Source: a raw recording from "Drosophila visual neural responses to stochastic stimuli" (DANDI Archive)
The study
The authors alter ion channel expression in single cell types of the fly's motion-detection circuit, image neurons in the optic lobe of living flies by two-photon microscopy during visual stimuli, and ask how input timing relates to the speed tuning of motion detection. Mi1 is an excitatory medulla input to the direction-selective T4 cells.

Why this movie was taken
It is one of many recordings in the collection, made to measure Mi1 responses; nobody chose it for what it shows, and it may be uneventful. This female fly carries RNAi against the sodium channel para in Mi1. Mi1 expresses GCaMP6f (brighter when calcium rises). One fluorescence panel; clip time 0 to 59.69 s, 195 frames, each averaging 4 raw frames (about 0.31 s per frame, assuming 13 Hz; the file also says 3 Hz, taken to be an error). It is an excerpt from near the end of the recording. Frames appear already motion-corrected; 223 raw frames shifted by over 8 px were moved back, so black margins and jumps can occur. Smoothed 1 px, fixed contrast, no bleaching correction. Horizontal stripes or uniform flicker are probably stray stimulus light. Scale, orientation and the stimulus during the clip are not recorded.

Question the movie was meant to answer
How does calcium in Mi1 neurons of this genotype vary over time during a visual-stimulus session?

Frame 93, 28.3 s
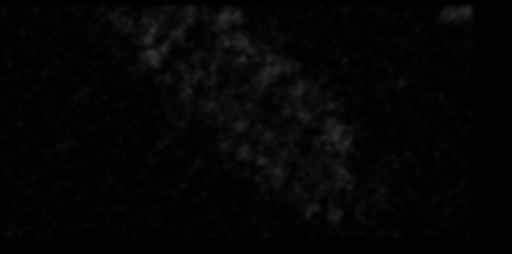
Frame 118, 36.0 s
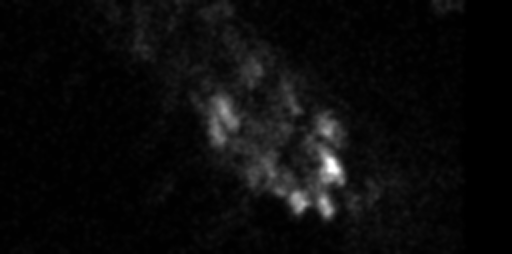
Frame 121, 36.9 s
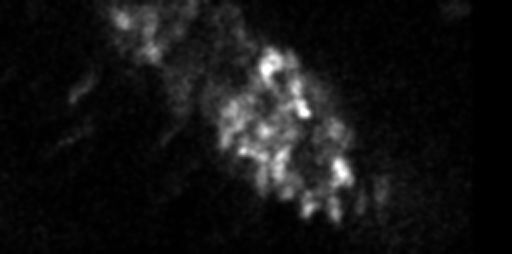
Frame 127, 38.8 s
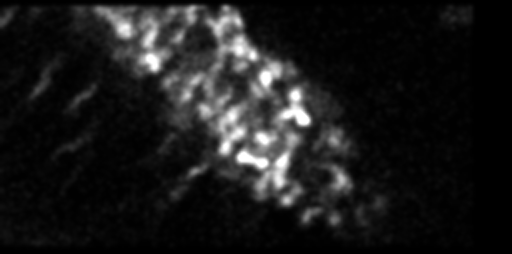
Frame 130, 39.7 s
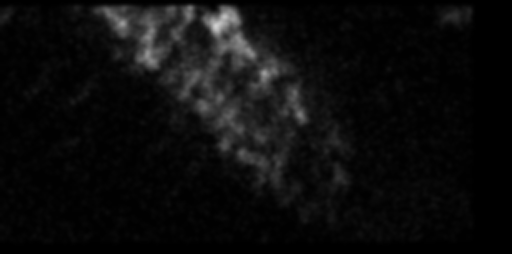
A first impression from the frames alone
The sweep leapfrogs a stripe of columns that joins late, and does so again in the later sweep. Seen: at 36.9 to 37.2 s the uppermost cluster and the middle arbors are bright while a stripe between them, running roughly parallel to the thin processes, stays dim; it fills by 38.8 s. The same skip appears at 48.9 to 49.2 s and fills by 49.8 s. Because the stripe later becomes strong, missing indicator does not explain it. Inference: a single edge crossing a continuous map should not skip columns. The drive may contain two bright features with a dark one between, or these columns may have slower or more inhibited input, or the plane may cut them so that their visual positions are out of sequence.

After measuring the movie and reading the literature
Fly medulla columns that briefly skip a wave
In one living fly's visual system, a narrow stripe of Mi1 columns stayed nearly dark while columns on both sides lit up in two of two slow rises of activity, then joined in order when a fast wave crossed; the picture on the screen is the likeliest cause, but it was not recorded.

Untestable first: no stimulus log or receptive-field map is stored, so the cause of this pattern is inferred. The claim covers one fly and a stripe with two regions of interest.

Mi1 cells carry brightness increments through the fly's medulla in a retinotopic array (PMC12488493). A bright edge crossing it should light neighbouring columns in order. The first reader saw a stripe passed over twice, in a fly with para knocked down in Mi1.

The observation holds, in 2 of 2 slow rises. In the first, the stripe sat at 0.07-0.18 of its range over frames 121-126 while columns on both sides peaked near 0.6-0.8, and reached 0.93-1.00 at frame 128. In the second it was 0.12-0.23 at frames 160-161 and full by 164. It lagged by about 1.6 s and 0.6 s. Unregistered traces show the same gap, so registration did not make it. Averaging four raw frames blurs timing to 0.31 s, which matters for the second, shorter gap; axial movement cannot be checked.

The word 'sweep' needs correcting. Each episode has a slower, patchy rise containing the gap, then a fast wave. The two waves run in opposite directions, and a third episode is another orderly crossing. In 3 of 3 waves decay time follows position (|rho| 0.92-0.99), with the stripe within about 0.2 frame of its expected place. In 4 of 4 fast activations the stripe matches its flanks (median ratios 0.94-1.17). These columns are therefore not simply slow, nor out of order along that axis.

The simplest account is that in the slow part light had not reached these columns: an edge crossing the imaged axis, or dark between bright regions. The mean trace matches a second fly of this genotype at a 45-frame offset (r=0.71, p=0.043 over five movies), a marginal hint of a shared stimulus. That fly also has a gap in the matching episode, but gaps are so common in the other movies that I do not count it as a repeat.

Against this, the stripe was also weaker in the earlier flicker period (median ratio 0.56), with the gap criterion met at frames 54-57. Fixed gain is disfavoured, because slow-phase ratios (0.17-0.31) lie below all flicker ratios (0.33-1.03). A threshold, inhibition or a dimmer part of the screen remains possible.

The paper could not be opened, so I cannot say whether it shows this. It is probably an ordinary retinotopic response to a patterned stimulus.

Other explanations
1. LOWER GAIN, HIGHER THRESHOLD OR SURROUND INHIBITION in the stripe (about 15%). For: weaker in the flicker period (median stripe/flank 0.56, gap criterion met at frames 54-57). Against: ratio about 1 in all 4 fast activations (medians 0.94-1.17). A fixed linear gain is disfavoured; a threshold or stimulus-dependent inhibition is not excluded. A dimmer or oblique part of the screen would also fit.
2. INTRINSICALLY SLOW COLUMNS (about 2%). Against: on-sequence decay in 3 of 3 waves; onset in C and D late by at most about 0.3 frame.
3. PLANE CUTTING COLUMNS OUT OF VISUAL ORDER. Disfavoured along the sweep axis in 3 of 3 waves. The orthogonal axis is untested and belongs to the leading account.
4. MOTION, FOCUS, REGISTRATION OR AVERAGING (about 4%). Registration and lateral shift do not make it: unregistered traces are the same. Averaging four raw frames blurs timing to 0.31 s but cannot create a 1.6 s gap; for B (0.6 s, two to three frames) it limits precision. Axial motion cannot be checked in one plane.
5. SPONTANEOUS WAVE (about 4%). For: stimulus unrecorded. Against: fast crossings in both directions and the marginal match with a second fly.

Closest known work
Nearest opened: PMC12488493 (passages): Mi1 and other columnar cells preserve retinotopy; Mi1 rows are not generally straight and visual space is sampled non-uniformly. Same: a retinotopic Mi1 map whose geometry shapes what a plane sees. Differs: anatomy and eye mapping; the passages read show no gap in Mi1 activity. Left as new: only the recorded instance, a stripe dim in two slow phases of one fly.
PMC6823504 (opened, passages): two-photon Mi1 imaging at ~13 Hz with ArcLight or iGluSnFR and full-field binary flicker on a panoramic screen. Differs: full-field, no spatial sequence.
PMC8891015 (opened, passages): Mi1 ON receptive fields; voltage responses to 30 deg/s edges. Differs: single-cell patch recording.
PMC10882054 (opened, passages): columns usually treated as uniform, with Tm9 variable in wiring and responses. Differs: Tm9, not Mi1; relevant only to the gain rival.
PMC5435463 (not opened, listing only): T4 input connectome.

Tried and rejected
The first registration script failed on a library argument and was rerun.
Slow columns and out-of-order columns along the sweep axis: disfavoured by decay timing, a test that does resolve opposite directions in A and B.
Fixed gain: disfavoured, since first-phase ratios lie below all flicker ratios.
Missing indicator, saturation, lateral shift and registration: rejected.
Gap scan: in the main movie gaps fall in adjacent bins (142-202), but in other movies they are widespread, so I withdrew other2's gap as a repeat.
Alignment of the flicker period with other2: r=0.60 at a different lag, not used.
A check's printout was truncated, so sweep directions in other2 come from a check.
No search result described such a gap in Mi1.

